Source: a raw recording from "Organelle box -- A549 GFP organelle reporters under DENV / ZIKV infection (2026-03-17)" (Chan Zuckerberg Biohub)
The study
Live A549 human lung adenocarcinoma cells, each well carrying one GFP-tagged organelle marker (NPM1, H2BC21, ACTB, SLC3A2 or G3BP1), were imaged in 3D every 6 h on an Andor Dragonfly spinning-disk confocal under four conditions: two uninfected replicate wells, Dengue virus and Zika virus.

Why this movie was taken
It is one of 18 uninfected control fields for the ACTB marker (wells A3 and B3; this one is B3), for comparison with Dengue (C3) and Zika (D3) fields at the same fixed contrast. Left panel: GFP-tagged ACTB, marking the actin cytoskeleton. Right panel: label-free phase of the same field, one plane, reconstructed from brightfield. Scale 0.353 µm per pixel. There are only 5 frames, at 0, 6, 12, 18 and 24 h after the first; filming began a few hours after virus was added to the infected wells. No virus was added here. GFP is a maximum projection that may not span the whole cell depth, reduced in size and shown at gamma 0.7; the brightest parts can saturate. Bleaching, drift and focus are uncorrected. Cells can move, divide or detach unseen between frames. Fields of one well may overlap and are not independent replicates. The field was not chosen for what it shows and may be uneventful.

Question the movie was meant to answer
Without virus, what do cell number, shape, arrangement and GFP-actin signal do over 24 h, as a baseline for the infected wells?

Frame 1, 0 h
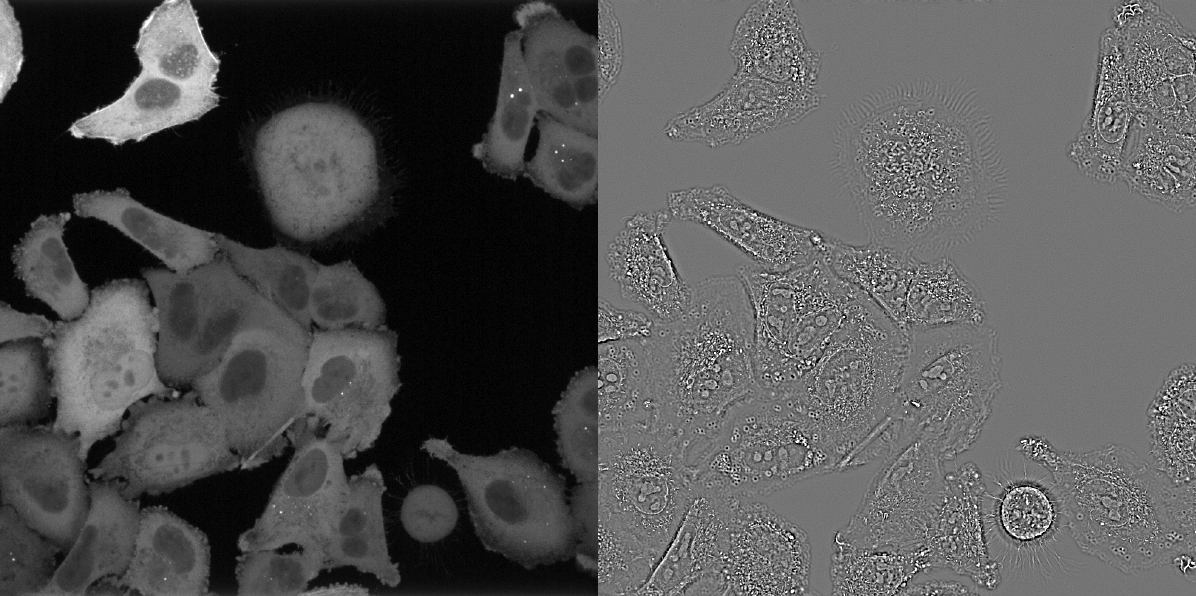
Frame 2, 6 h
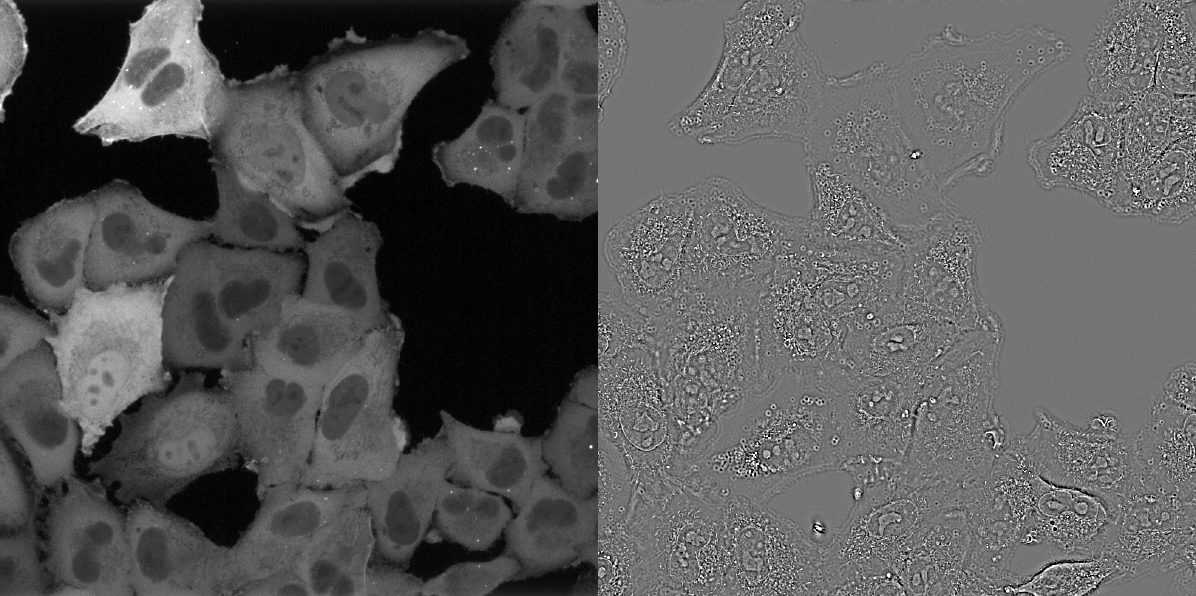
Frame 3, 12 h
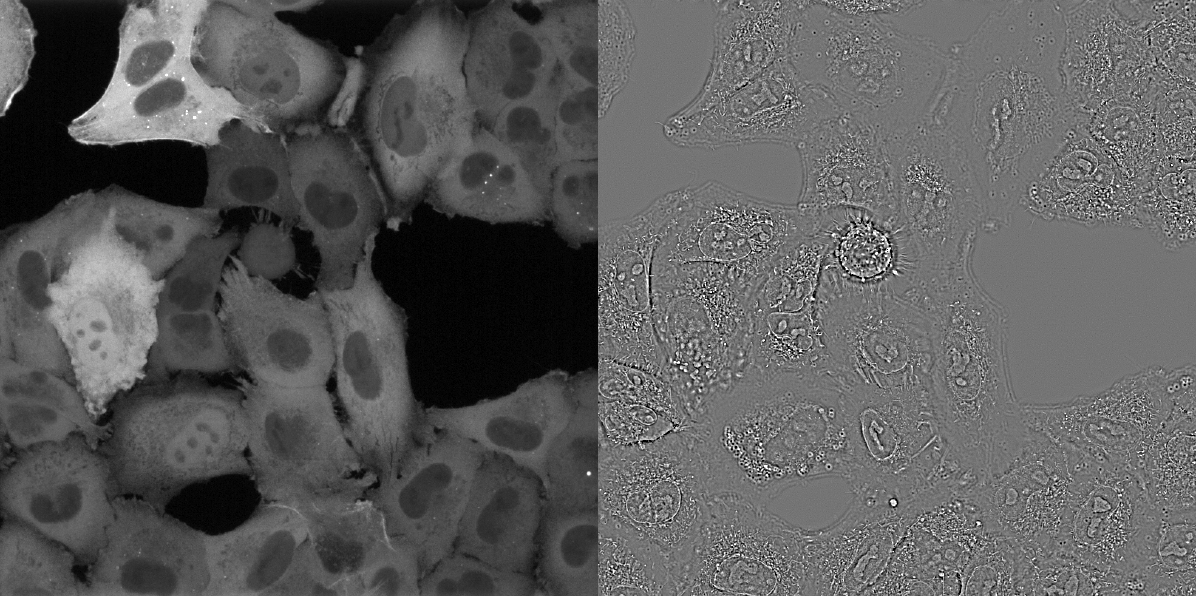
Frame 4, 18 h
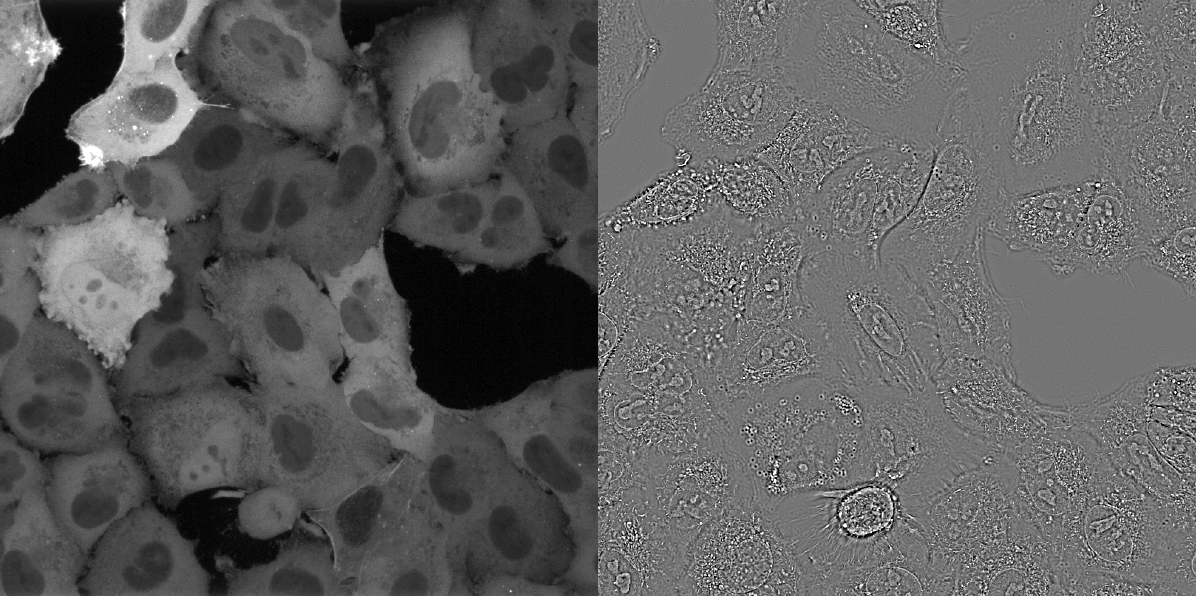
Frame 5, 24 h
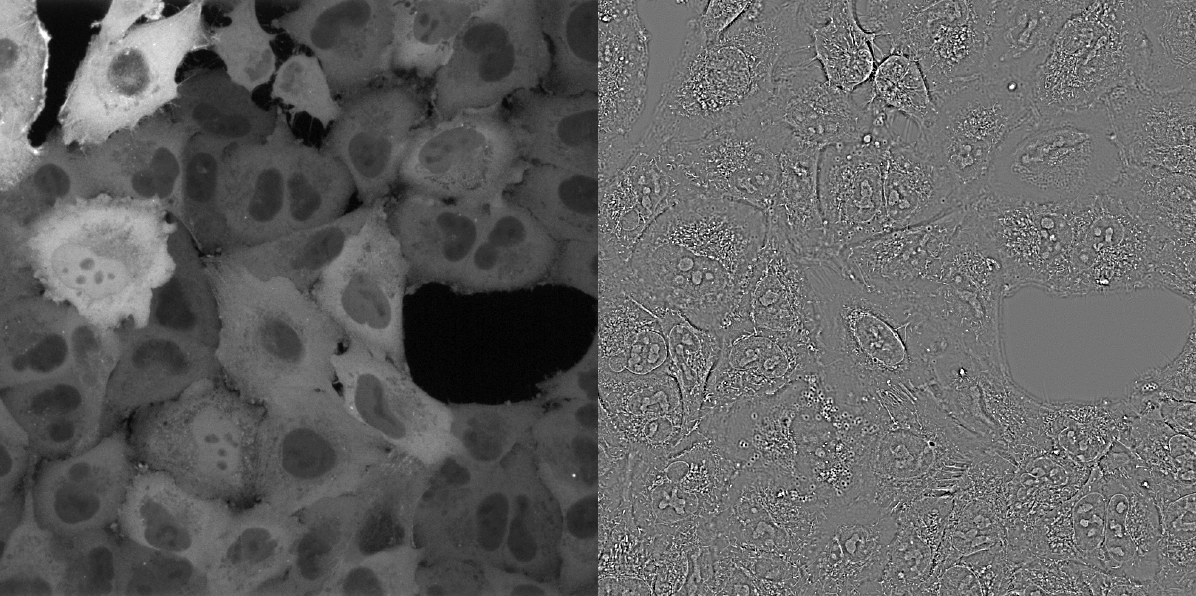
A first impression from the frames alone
Persistent high nuclear GFP-actin in two cells that do not visibly divide, one of them loaded with vesicles. In all five frames both nuclei keep GFP signal close to or above nearby cytoplasm, with only the nucleoli excluded, while most neighbours have dark nuclei. The two cells differ strongly in total brightness, so expression level alone does not explain it. Neither is seen to divide while the field goes from roughly 30 to 50 nuclei. The dimmer cell also holds conspicuous phase-visible vesicles from 0 to 24 h. Actin is normally kept low in nuclei by export (exportin 6), so the long-lived state could reflect altered transport, stress, cell-cycle arrest or senescence, or a differentiated lipid-rich state; cleaved free GFP is a plain alternative.

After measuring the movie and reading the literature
Two cells keep GFP in their nuclei
In an uninfected culture whose actin carries a green tag, two cells kept about as much green signal in the nucleus as in the cytoplasm, or more, in all five frames over 24 hours while the neighbours measured had dark nuclei; whether that signal is actin or stray tag was not testable.

What the signal is could not be tested: separating GFP-actin from free GFP needs a blot, an independent nuclear-actin probe or optical sections. The one available test, actin-like texture in the cytoplasm, did not distinguish the two cells from ordinary ones.

What is seen is firm but small. Actin is usually kept scarce in the nucleus by export (established knowledge), and ordinary nuclei in this uninfected A549 field hold about half the GFP of nearby cytoplasm: 0.42-0.71 in 35 of 35 measurements. The two reported cells differ in 5 of 5 frames: 1.07-1.17 in the bright knobbly cell, 1.26-1.45 in the dimmer vesicle-rich one. A brighter cell stays at 0.37-0.47, so brightness alone does not set the ratio. Nucleoli show as dark holes, so the GFP is inside the nucleus.

The raw data are reduced to a maximum projection, which could inflate these ratios where cytoplasm is thin. It did so partly: the vesicle-rich cell ranges from 1.19 to 1.95 with ring choice, and the bright cell is 0.93-1.06 against its whole cytoplasm. "Close to equal" is safe for the bright cell; "above" only for the other. Projection is unlikely to turn a ratio of 0.5 into 1 in the thick, bright cell (inference).

The pair is not unique. A third cell at the field edge has 1.18 at 0 h. In well A3 one cell stays at 0.93-1.08 for 24 h, and in another B3 field two adjacent cells have 0.95 and 0.92 at 24 h. That is 2 of 5 other movies; one uninfected and one Dengue field showed no equally clear case by eye. Frequency was not measured. A giant mitotic cell is followed by two cells of intermediate, drifting ratio, 0.67-0.97; that they are its daughters is inferred.

Arrest, senescence and a lipid-rich state are untested. Two cells not seen to divide in 24 h is weak evidence, and granule counts do not separate the vesicle-rich cell from a neighbour.

My best guess, at about 50%, is a reporter difference in a few cells, because untargeted EGFP spreads equally between nucleus and cytoplasm (PMC2843706) and the ratio is steady and independent of brightness. Against it stand the excess above equality, the ordinary texture and the drifting pair. Altered actin transport remains at about 25%. Inheritance was not traced.

No paper accompanies the record, and searches found no report of this pattern. What is new is only its occurrence in this line: an occasional GFP-filled nucleus belongs to the uninfected baseline.

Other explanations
1. True raised nuclear actin through altered transport (exportin 6, importin 9, RASSF1A): about 25%. For: signal is in the nucleus, B exceeds equality, cytoplasmic texture is ordinary. Against: nothing here separates actin from free GFP.
2. Cell geometry in the projection (thick nucleus, thin or organelle-filled cytoplasm) as the main cause: about 13%, and a likely contributor in B and the mitotic pair. For: B's ratio depends on ring (1.19 to 1.95); A is 0.93-1.06 against its whole cytoplasm. Against: a large flat ordinary cell in uninfected2_8 is 0.44.
3. Senescence or arrest with nuclear G-actin: about 8%. For: no division seen, large nuclei at 18-24 h. Against: two cells over 24 h at 6 h spacing cannot test arrest, and no marker exists; an intermediate-ratio pair followed a mitosis.
4. Cytoplasm lying over the nucleus, saturation or gamma as sole cause: about 2%. Nucleolar holes, no saturation in the rings and linearised values speak against it.
5. Lipid-rich or differentiated state: about 2%. A lacks B's conspicuous clusters; a droplet-bearing cell in uninfected1_6 has a dark nucleus.

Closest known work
Nearest opened: PMC2843706. Soluble EGFP is equally distributed between nucleus and cytoplasm in COS-7 cells, EGFP-LC3 enriched about 1.8-fold. Same: near-unity ratio for a small untargeted protein. Differs: other cells and protein. Left as new: only that a few cells of this GFP-ACTB A549 line show such a ratio, held for 24 h in three.
PMC6694222 (opened; keyword search found no passage; abstract read): RASSF1A and exportin 6 maintain nuclear actin. Abstract describes no spontaneous minority of GFP-high nuclei.
PMC13144380 (opened): c-Myc-induced senescence in lung cells including A549; abstract states increased nuclear G-actin. Differs: induced, stained fixed cells, no GFP-actin tracking.
PMC12860355 (abstract only): importin 9 and actin import; mechanism only.
PMC4110419 (abstract only): NLS-tagged EYFP-actin can be dispersed in the nucleoplasm; nuclear filaments go with a mitotic block. Differs: forced targeting.

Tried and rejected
Saturation, gamma and overlying cytoplasm as sole cause. Brightness as cause. Went against my reading: A falls to 0.93-1.06 against its whole cytoplasm; cytoplasmic texture does not separate A and B from ordinary cells; the mitotic pair's ratios drift. Vesicle link: granule count does not separate B from a neighbour. Link to non-division not testable; nuclei were not rigorously counted. Discarded from a check: cells Q and R and the two early 'dk' ellipses in uninfected1_6, where ring or ellipse ran off the cell (Q's 0.82 at 18-24 h would have been below 1). Searches found no direct precedent for clonal heterogeneity of GFP-actin knock-ins or variability of nuclear actin.

